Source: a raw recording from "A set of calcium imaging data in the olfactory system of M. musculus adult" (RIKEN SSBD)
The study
In vivo two-photon GCaMP imaging of the adult mouse olfactory system, comparing activity during nasal airflow (natural breathing, artificial sniffing or continuous flow) and during odors at several dilutions.

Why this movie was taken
It is one trial of many in a benzaldehyde/valeraldehyde series, with periodic or continuous airflow. Here the labels indicate benzaldehyde 1:100 with continuous airflow replacing sniff pulses; the odor itself may be pulsed. The signal is from mitral/tufted cells in the olfactory bulb, inferred to be dendrites in glomeruli; the GCaMP variant is not recorded. Both panels show the same 509 x 24 µm strip (0.66 µm per pixel, enlarged 3x). Top: fluorescence in gray, fixed contrast, lightly smoothed. Bottom: dF/F against the mean of 47-52 s, 4 µm blur; black no change, red +30%, yellow +80%, white +150% or more, blue -25%, cyan -50%. There are 207 frames, 0.106 s apart, each the mean of 3 scans, covering 47.0-68.8 s of a 76 s recording. Odor onset is not recorded; about 54 s is inferred from other trials. No motion or bleaching correction; detector offset not subtracted.

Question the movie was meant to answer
Does mitral/tufted cell calcium change around odor presentation under continuous airflow, and if so when, where and in which direction?

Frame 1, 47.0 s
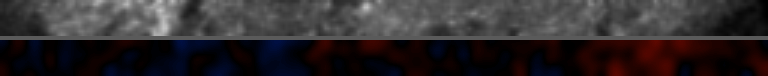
The strip crosses the neuropil of the mouse olfactory bulb, where mitral and tufted cells, the bulb's output neurons, probably spread their dendritic tufts inside glomeruli. In the mouse bulb generally, sensory axons carrying the same odorant receptor converge on a glomerulus and release glutamate onto these tufts, while periglomerular and other interneurons restrain them. GCaMP reports the resulting dendritic calcium, so excitation should raise fluorescence and inhibition can lower it if the cells are already active. Sensory neurons can also respond to airflow itself, and sniffing normally packages input into rhythmic bursts. Continuous flow removes the imposed sniff pulses, so the trial asks whether benzaldehyde still shifts calcium, and in which glomeruli.

The dendrites now appear to be in their pre-odor state, about 7 s before the inferred onset. Labelled neuropil fills most of the strip, interrupted by darker gaps that may be vessels or glomerular borders. Calcium is near baseline almost everywhere, but one broad patch beside the dim margin is slightly raised, by about 5% on average and 10-15% in spots, and another stretch near the brightest neuropil is slightly low. These small regional differences could be spontaneous or airflow-driven activity, but detection noise or slight tissue movement could produce them in one frame.

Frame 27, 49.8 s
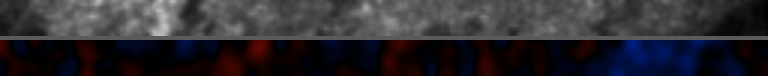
The mitral and tufted cell dendrites remain at a fluctuating pre-odor baseline, with no sustained change in calcium. The patch beside the dim margin, raised at 47.0 s, is at baseline by 48.0 s, rises again to about 7% at 48.2-48.3 s and is about 6% low at 49.8 s. It therefore marks no lasting regional difference, and the low stretch near the brightest neuropil does not persist either.

A rise of about 4% spans more than half the strip at 48.4 s and is gone within about half a second, followed by a dip of only a few percent at 49.3 s. Such shared swings could reflect common airflow-driven input or spontaneous network activity. However, they cross the dark gaps between neuropil regions and reverse quickly for a calcium signal, so slight tissue movement or detection noise is at least as likely. A convincing odor response should outlast these swings or clearly exceed them.

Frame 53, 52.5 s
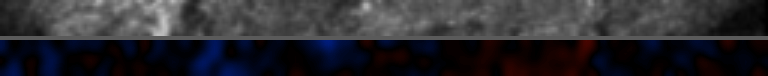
The mitral and tufted cell dendrites are still at baseline: no region gains or loses calcium for longer than the flicker already described. The neuropil beside the dim margin keeps changing sign, about 6% low at 49.8 s, slightly raised at 50.2 s, low at 50.7 s, near baseline at 51.1 s and about 5% low at 52.1 s. Decay that quick would be unusual for dendritic GCaMP signals, so these swings are probably mostly noise or movement. None settles into a sniff-like rhythm, as expected if continuous flow has removed the imposed pulses.

The strongest rise, about 7% across a patch at 51.6 s with a brighter spot inside it, lies just across the dark gap from the brightest neuropil. A streak crosses the gap at that moment, and the rise has faded by 52.1 s, favouring a brief tissue shift over a glomerular burst.

At 52.5 s a stretch of dendrites is raised by only about 5%, ending near a darker border. This could be one glomerulus receiving spontaneous or airflow-driven input, but it was absent at 52.1 s and needs to persist to count.

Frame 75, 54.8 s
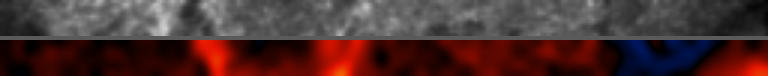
The mitral and tufted cells now show the first calcium rise that clearly exceeds the baseline flicker. They stay within that flicker until 54.7 s, then by 54.8 s dendrites just across the dark gap from the brightest neuropil, and an oblique process nearer mid-strip, rise about 25%, reaching 35-40% in places. Thin processes brighten there while the gap and brightest neuropil keep their positions, so a simple tissue shift is less likely. The near-simultaneous onset fits odor-driven glutamate release from sensory axons soon after the inferred onset near 54 s, and the separate foci suggest that some glomeruli or cells are driven earlier or harder.

A rise of roughly 5-10% covers most other neuropil. A patch beside the dim margin is only about 3% low, no more than in the flicker before, so it gives no evidence of inhibition; these dendrites have simply not responded yet. The rise at the margin itself is uncertain because low baseline fluorescence exaggerates dF/F. One frame cannot exclude movement; persistence is the test. The weak stretch at 52.5 s failed it, vanishing by 52.9 s.

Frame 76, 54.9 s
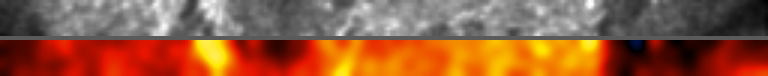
The mitral and tufted cells are now strongly excited: within about 0.1 s, dendrites from mid-strip to the sharp border before the dim margin jump from under 10% to about 50-70% above baseline. The narrow patch across the dark gap from the brightest neuropil averages about 75%, more in its centre, while most other neuropil rises less. Processes brighten in place and the borders hold, and the neuropil just past the sharp border stays near baseline, so movement or a global brightness change is unlikely.

The likely cause is a near-synchronous burst of glutamate from odor-activated sensory axons, opening calcium entry through receptors and voltage-gated channels. The sharp edge probably marks a glomerular boundary; the excited stretch is about 180 µm long, whereas adult mouse glomeruli have a median effective diameter near 78 µm (PMC12686850), so it probably includes several.

The foci seen at 54.8 s were partly early risers, since the broad stretch is now catching up. Neuropil past the border has reached only about 7%, so its cells are either unresponsive or slower.

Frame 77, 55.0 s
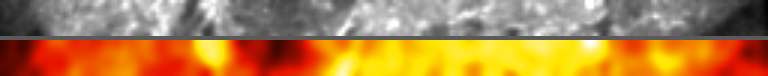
The mitral and tufted cells are recruiting a second, later group of dendrites. Just past the sharp border, neuropil that stayed near baseline at 54.9 s jumps to roughly 40-80% within one frame, about 0.1 s behind its neighbours. The border therefore separates early from late responders at least as much as strong from weak, which revises its earlier reading as the edge of the response. The late cells probably belong to another glomerulus whose sensory axons fire later, perhaps through lower receptor sensitivity; delayed release from local inhibition is also possible.

The mid-strip stretch climbs further, to about 80-100%, whereas the narrow patch across the dark gap stays near 80-90%, as if its rise is levelling off. Neuropil on the other side of the gap gains more modestly. The darker neuropil between that patch and mid-strip stays at about 10-30%, so activation remains selective. Because processes brighten largely in place, a tissue shift explains little beyond the dim margin's edge.

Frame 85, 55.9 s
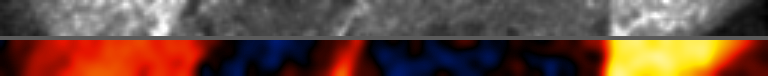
The mitral and tufted cells have split into groups with different time courses, and a second cycle of activity has begun. The mid-strip dendrites and the narrow patch across the dark gap lose most of their calcium by 55.4 s, falling from about 80% to 20% or less, which implies a fast GCaMP and an abrupt loss of drive. The late group peaks afterwards, at about 140% at 55.3 s, fades to about 30% by 55.7 s, then rebounds to nearly 100% at 55.9 s. The oblique process recovers first, to about 50% at 55.7 s, with a small mid-strip rise, so the late group again follows the early group by about 0.2 s. The brightest neuropil holds about 50% until 55.7 s and then eases.

Two peaks about 0.6 s apart in both groups suggest that odor arrives in pulses, each exciting one set of glomeruli earlier than the other. Variable onset of glutamate input is known in mouse glomeruli (PMC8059884); local inhibition could add delay. Mid-strip's second rise is far smaller than its first, which suggests adaptation or inhibition after the first burst, but it has only just returned to baseline. The late group's border is straight across this narrow strip and probably a tissue boundary, since companion trials show it curving nearby.

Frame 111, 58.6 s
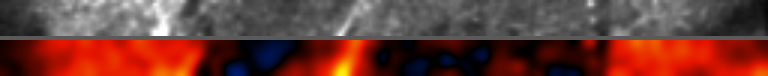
The mitral and tufted cells now follow a regular 0.6 s rhythm, with two groups nearly opposite in phase. The late group peaks at about 90-105% above baseline at 55.9, 56.5, 57.2, 57.8 and 58.3 s and falls to about 30-35% between peaks. The oblique process swings between about 15% and 50%, and mid-strip between about 10% above and 13% below baseline, both peaking as the late group reaches its trough. The brightest neuropil keeps time with them, varying between about 20% and 40% without returning to baseline, so its excitation has lasted over 3 s.

The rhythm was absent before the odor and matches the 0.6 s sniff interval of companion trials, so pulsed odor delivery is the simplest explanation. Mouse mitral and tufted cells can follow odor pulses faster than this (PMC9145232). The late group would then respond nearly half a cycle after its neighbours, through slower sensory input or delaying inhibition.

A depth shift could also make one set of branches sharpen as another fades. However, the texture of the brightest neuropil barely changes between phases and sideways movement differs by only about 0.2 µm, so the swings are probably mainly calcium.

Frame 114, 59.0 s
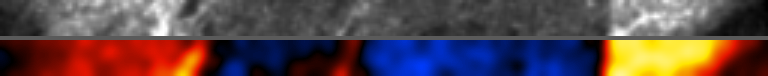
The late group of mitral and tufted dendrites surges again while the mid-strip dendrites fall below their pre-odor level, the seventh late-group peak since 55.3 s. Late-group calcium is about 30% above baseline at 58.7 s, about 70% at 58.9 s and 90% at 59.0 s. Over the same two frames, some 150 µm of mid-strip neuropil slides from slightly above baseline to about 13% below, and the oblique process drops from about 35% to under 10%. The brightest neuropil eases with them, from about 32% to 22%, while a thin process at the edge of the dark gap brightens with the late group.

The early cells are probably losing calcium from the last odor pulse just as the late cells respond to it. The dip below baseline needs something more: lateral inhibition recruited by the late group, or a brief loss of the airflow-driven input that sustains tonic activity. In other mice, suppressed calcium in these cells usually accompanied reduced glutamate input (PMC8059884), which favours the second. A branched process sharpens in the late group as the oblique one blurs, as a depth shift would also do, but active branches standing out from dimmer neighbours look the same.

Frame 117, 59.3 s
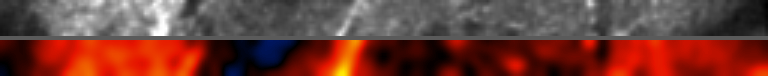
The late group of mitral and tufted dendrites loses its calcium signal again while mid-strip recovers, reversing the swing of 59.0 s. The late group falls from about 90% to 75% at 59.1 s, 45% at 59.2 s and 25% at 59.3 s. The oblique process climbs from under 10% to about 43%, and mid-strip neuropil returns from 13% below baseline to about 9% above it.

The late group's fall, nearly halving each 0.1 s at its fastest, is quick but no quicker than after the first burst at 55.3 s, so it is compatible with GCaMP decay between odor pulses. The early group's rise would be its response to the next pulse. Waning drive to the late glomerulus might also lift inhibition from mid-strip. Its branched process fades just as the oblique one sharpens, so a small depth shift may add to the exchange, but none is needed to explain it.

The brightest neuropil rises with the early group, to about 34%. It stays well above baseline throughout the cycle and remains the steadier sign of a sustained response.

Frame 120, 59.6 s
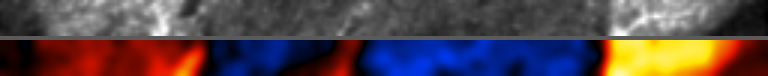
The late group of mitral and tufted dendrites peaks for the eighth time while most neighbouring dendrites lose signal. Late-group calcium climbs from about 25% to 40% at 59.4 s, then 80-90% at 59.5-59.6 s. The oblique process fades in step, from about 43% to 9%, and mid-strip neuropil goes from about 9% above baseline to 14% below. The darker neuropil on the oblique process's other side also dips, to about 8% below.

The mid-strip decline begins in the same frame as the late rise, so it shows no clear delay of the kind lateral inhibition might add. The early cells falling between odor pulses, as the slower cells respond, would give the same exchange. The peak comes about 0.6 s after the last, keeping the regular rhythm; breathing movement would be expected before the odor too, and no such rhythm was seen then.

The brightest neuropil eases to about 17%, in phase with mid-strip. Its sustained response therefore rides on the same rhythm as the early group and is less steady than I said at 59.3 s.

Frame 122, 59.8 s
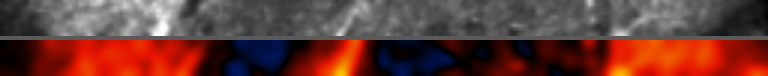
The late group of mitral and tufted dendrites loses calcium signal again while its neighbours recover, continuing the rhythmic exchange. Late-group signal falls from about 88% above baseline to 64% at 59.7 s and 38% at 59.8 s. The oblique process climbs in step, from about 9% to 36%. Mid-strip neuropil returns from 14% below baseline to near it, while part of the darker neuropil across the oblique process stays about 5% low.

The next odor pulse is probably reaching the early glomeruli as the late one relaxes. Waning late-group output could lift inhibition from mid-strip as well. The late group's branched process blurs as the oblique one sharpens, but branches whose calcium rises stand out from their surroundings without any focus change. The absence of comparable swings before the odor also argues against ordinary breathing movement.

The brightest neuropil regains about 28%, so its easing at 59.6 s was part of this cycle rather than a fading response. Both it and the late group stay above baseline in either phase, consistent with sustained excitation beneath the rhythm.

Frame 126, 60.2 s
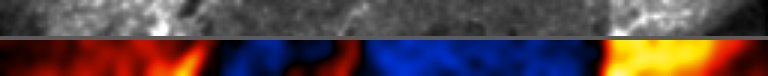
The late group of mitral and tufted dendrites regains its signal as the mid-strip dendrites fall below their pre-odor level, the ninth peak in the rhythm. Late-group signal dips to about 23% above baseline at 59.9 s, reaches 48% at 60.0 s and stays near 80% at 60.1-60.2 s. Mid-strip neuropil goes from about 14% above baseline to 12% below, and the oblique process drops from about 44% to 9%.

The mid-strip fall starts as the late group begins to rise, so nearly opposite response timing to a shared odor pulse could account for most of it, with lateral inhibition or lost tonic drive taking mid-strip below baseline. Late-group branches sharpen as the oblique process and a small bright structure at the border fade, each following the calcium of its own group.

The brightest neuropil eases to about 17% while a thin streak at its gap-side edge rises to about 50%, peaking with the late group as before. Because sideways movement within the cycle is only about 0.1-0.2 µm, this streak is better read as a separate process with late timing than as a shifted edge.

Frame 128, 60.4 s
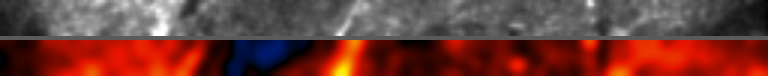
The late group of mitral and tufted dendrites loses its calcium signal again as the mid-strip dendrites recover, completing another cycle of the exchange. Late-group signal falls from about 80% above baseline to 50% at 60.3 s and 30% at 60.4 s, while the oblique process climbs from about 9% to 42%. Mid-strip neuropil rises from 12% below baseline to about 12% above it, slightly sooner near the late group's border.

The early glomeruli are probably answering the next odor pulse, about 0.6 s after their previous rise. Inhibition lifting across neighbouring glomeruli could produce a spatial order, but the differences along mid-strip are small. Late-group branches blur as the oblique process sharpens and the small border structure reappears, as each group's calcium changes.

Part of the darker neuropil across the oblique process stays about 5-9% low throughout, as it did at 59.8 s. It never joins the excitation of its neighbours, so mild suppression is possible, although slow depth drift could mimic it. The brightest neuropil regains roughly 26%, still supporting sustained excitation.

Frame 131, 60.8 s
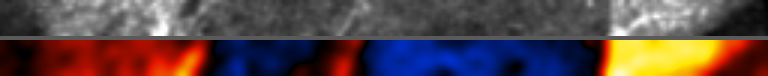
The late group of mitral and tufted dendrites reaches its tenth peak, and mid-strip dendrites again fall below their pre-odor level. Late-group signal is near 26% above baseline at 60.6 s, jumps to about 67% at 60.7 s and reaches 92% at 60.8 s. The oblique process fades in step, from about 42% to 12%. Mid-strip drops from about 16% above baseline to baseline at 60.7 s and about 11% below at 60.8 s.

Ten late-group peaks now span 5.5 s at intervals averaging 0.61 s. Such regularity, starting only with the first burst, fits pulsed odor far better than spontaneous movement. Two phase-shifted responses to the pulses explain the alternation, with lateral inhibition or reduced tonic drive needed only for the below-baseline part.

Later mid-strip peaks are a small fraction of the first, about 83% at 55.1 s, while the late group has kept roughly two-thirds of its first peak. The early glomeruli have therefore adapted or become inhibited much more strongly. The brightest neuropil eases to about 18%, still raised.

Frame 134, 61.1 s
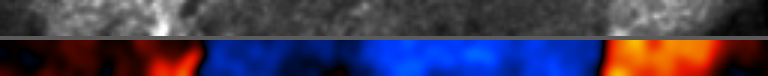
The mitral and tufted cells now break the alternation: nearly all dendrites lose calcium signal together. Late-group signal holds near 90% to 60.9 s, then slips to 73% at 61.0 s and 47% at 61.1 s, yet the oblique process does not recover as in earlier cycles, fading from about 12% to 7% below baseline. Mid-strip sinks progressively to about 22% below, the deepest dip so far, and the darker neuropil across the process reaches about 13% below. The brightest neuropil drops to about 7%, with nearly 30% remaining in the streak at its gap-side edge.

The early group has missed its next rise, which suggests that the odor pulses have ended and the late group is completing its response to the last one. Loss of airflow-driven tonic activity, or lingering inhibition, would then pull mid-strip below baseline. The late group's fall runs at about the same rate as in earlier cycles, which supports reading those drops as GCaMP decay too. A depth shift could contribute as its branches soften, but would not readily dim all regions together. Odor offset is unrecorded; a lasting decrease would strengthen the neural reading.

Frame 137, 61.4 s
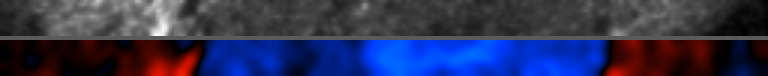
The mitral and tufted cells extend the shared decline instead of swinging back, which strengthens the case for a real loss of drive. Late-group calcium falls smoothly, from 47% above baseline to about 24%, 12% and finally 8% at 61.4 s, slowing as it nears baseline, as expected when calcium influx stops and GCaMP relaxes. The early group should have peaked again near 61.2 s, but mid-strip holds about 24% below baseline and the oblique process sinks to about 13% below, so no further pulse seems to have reached these glomeruli. A slow depth drift remains possible.

Odor delivery may have ended or paused, withdrawing glutamate from both groups. The mid-strip dip has already outlasted its predecessors, suggesting that persistent interneuron inhibition or reduced airflow input is holding down tonic activity there. Work in other mice found that suppressed calcium in these cells mostly tracked a fall in glutamate input (PMC8059884), which favours reduced drive. The brightest neuropil keeps only about 5%, with 15-20% in the streak at its gap-side edge, so its sustained excitation has largely ended too.

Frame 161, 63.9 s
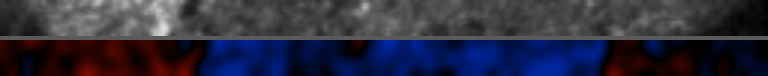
The mitral and tufted cells settle into an after-response state: the late group returns nearly to baseline while mid-strip dendrites stay below it and only slowly recover. Late-group calcium rebounds briefly, from about 8% to 28% above baseline at 61.9 s, and is near 5% by 62.4 s. Mid-strip does not share this rebound; it could be residual odor reaching only the late glomerulus, or rebound firing after inhibition. Mid-strip neuropil goes from about 24% below baseline to 18%, then about 10% at 63.9 s, with small reversals.

This dip of nearly three seconds suits reduced tonic sensory input or lingering interneuron inhibition after odor drive ends. Simple bleaching fits poorly, because the signal is recovering and the brightest neuropil stays about 5% raised, but slow depth drift remains possible.

The 0.6 s exchanges have stopped completely. Breathing movement unrelated to the odor should have continued, so the earlier swings were tied to the odor, most simply as responses to odor pulses; odor-evoked breathing is a weaker alternative.

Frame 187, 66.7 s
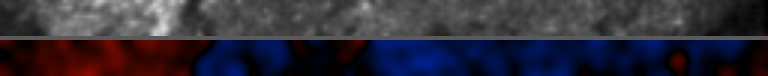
The mitral and tufted cells remain in the after-response state, and mid-strip recovery proves slow and unsteady. Mid-strip calcium signal wavers about 10-13% below baseline from 64.2 to 65.7 s, then eases to roughly 6% below by 66.7 s, so the recovery under way at 63.9 s had stalled. This deficit has now lasted over five seconds. Prolonged interneuron inhibition or adapted, reduced airflow-driven input could sustain it, although slow depth drift or partial bleaching could contribute.

The late group keeps no broad excitation. Apart from a small spot that brightens at 64.4 s and fades unevenly, it hovers within a few percent of baseline, slightly below it by 65.7 s, so its border with mid-strip weakens. The brightest neuropil stays about 6-9% raised, arguing against uniform bleaching, but this could be lingering activity or drift.

The rhythmic exchanges do not return, which further supports a link to odor delivery.

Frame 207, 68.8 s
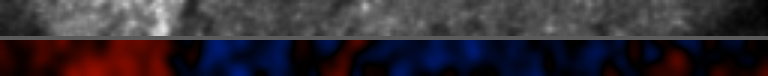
The mitral and tufted cells stay in their after-response state, with no new burst and only a hint of recovery. Mid-strip calcium signal wavers between about 7% and 10% below baseline until 68.3 s, then is within 3% of it at 68.5-68.8 s. Half a second cannot establish recovery, since an earlier easing stalled. The late group hovers at or just below baseline with scattered small spots, so its excitation has ended.

The brightest neuropil stays raised, now about 10%. Leftover odor-evoked calcium should be fading rather than slowly growing, so renewed tonic drive or slow depth drift is more likely than the lingering activity I suggested at 66.7 s.

Overall, the trial supports a near-synchronous calcium rise under continuous flow from 54.8 s, then a 0.6 s rhythm in which two groups of dendrites respond nearly half a cycle apart, ending with a shared decline from about 61 s. Pulsed odor with region-specific delays explains the rhythm best. The later mid-strip deficit probably includes reduced activity, but inhibition, drift and partial bleaching remain unresolved.

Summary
In the mouse olfactory bulb, sensory axons release glutamate onto mitral and tufted cell dendrites inside glomeruli, while local interneurons restrain them. GCaMP reports the resulting dendritic calcium. Until 54.7 s these dendrites only flickered within a few percent of baseline, without rhythm. From 54.8 s they were excited almost together: mid-strip dendrites and a narrow patch near the brightest neuropil reached about 80% above baseline at 55.1 s, and a neighbouring group peaked about 0.2 s later, near 140%. By 55.4 s the early dendrites had lost most of their signal, while the brightest neuropil kept a moderate rise.

The late group then peaked every 0.6 s, ten times from 55.3 to 60.8 s, swinging between about 25-35% and 85-105%. Mid-strip, the oblique process and the brightest neuropil followed the same rhythm nearly half a cycle apart, with mid-strip dipping 8-14% below baseline. No such rhythm preceded or followed the odor response. From 61.0 s signal declined together, leaving mid-strip about 24% low at 61.4 s and mostly 6-13% low from 63.9 s until about 68.3 s; the late group settled near baseline.

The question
Yes, calcium changes near the inferred odor time. The rise from 54.8 s far exceeds the flicker before it, spreads across most neuropil and differs in timing and size between regions. The direction is first upward nearly everywhere. During the next 6 s the brightest neuropil and late group stay raised, whereas mid-strip oscillates around baseline; afterwards mid-strip stays low. The 0.6 s rhythm under continuous flow is best explained by pulsed odor, because the two companion trials with periodic airflow carry the same rhythm before odor and this one does not. Movement is a poor main cause: sideways shifts within the cycle are about 0.1-0.2 µm, and the texture of the brightest neuropil scarcely differs between phases. Small depth changes, slow drift and bleaching are less well excluded for the lasting decreases. Stimulus timing is unrecorded and no odor-free trial was examined, so attribution to benzaldehyde, and any effect of continuous flow itself, remains unproven.

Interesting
1. The late group and mid-strip alternate because their peaks are offset by about 0.28 s in a 0.6 s cycle. In the two companion valeraldehyde trials with periodic airflow, the corresponding regions, though in a different focal plane, are nearly in phase during odor (offset about 0.03 s). The phase may therefore depend on the odor or airflow regime, through receptor-specific latency or local inhibition. Confidence that the alternation is mainly neural is moderate to high. Test: record odor valve timing and respiration, add a calcium-insensitive red marker, and compare both odors in both airflow regimes.

2. Mid-strip dendrites stay low for about seven seconds after 61 s. Mid-strip is also about 15% low after odor in both valeraldehyde trials, which makes drift alone less likely. Reduced sensory input could withdraw tonic activity, since suppressed calcium in these cells usually tracks reduced glutamate (PMC8059884); prolonged inhibition is the alternative. Confidence is moderate that activity falls, low for the mechanism. Test: image glutamate or sensory axon terminals, and use GABA receptor antagonists with depth tracking.

3. Mid-strip responds strongly once, about 80%, then reaches only 7-19% on later cycles, whereas the late group keeps about two-thirds of its first peak. Stronger adaptation of the early glomeruli's sensory axons or feedforward inhibition could do this. Confidence in the difference is high, in the cause low. Test: vary pulse interval and concentration while imaging axon terminals.

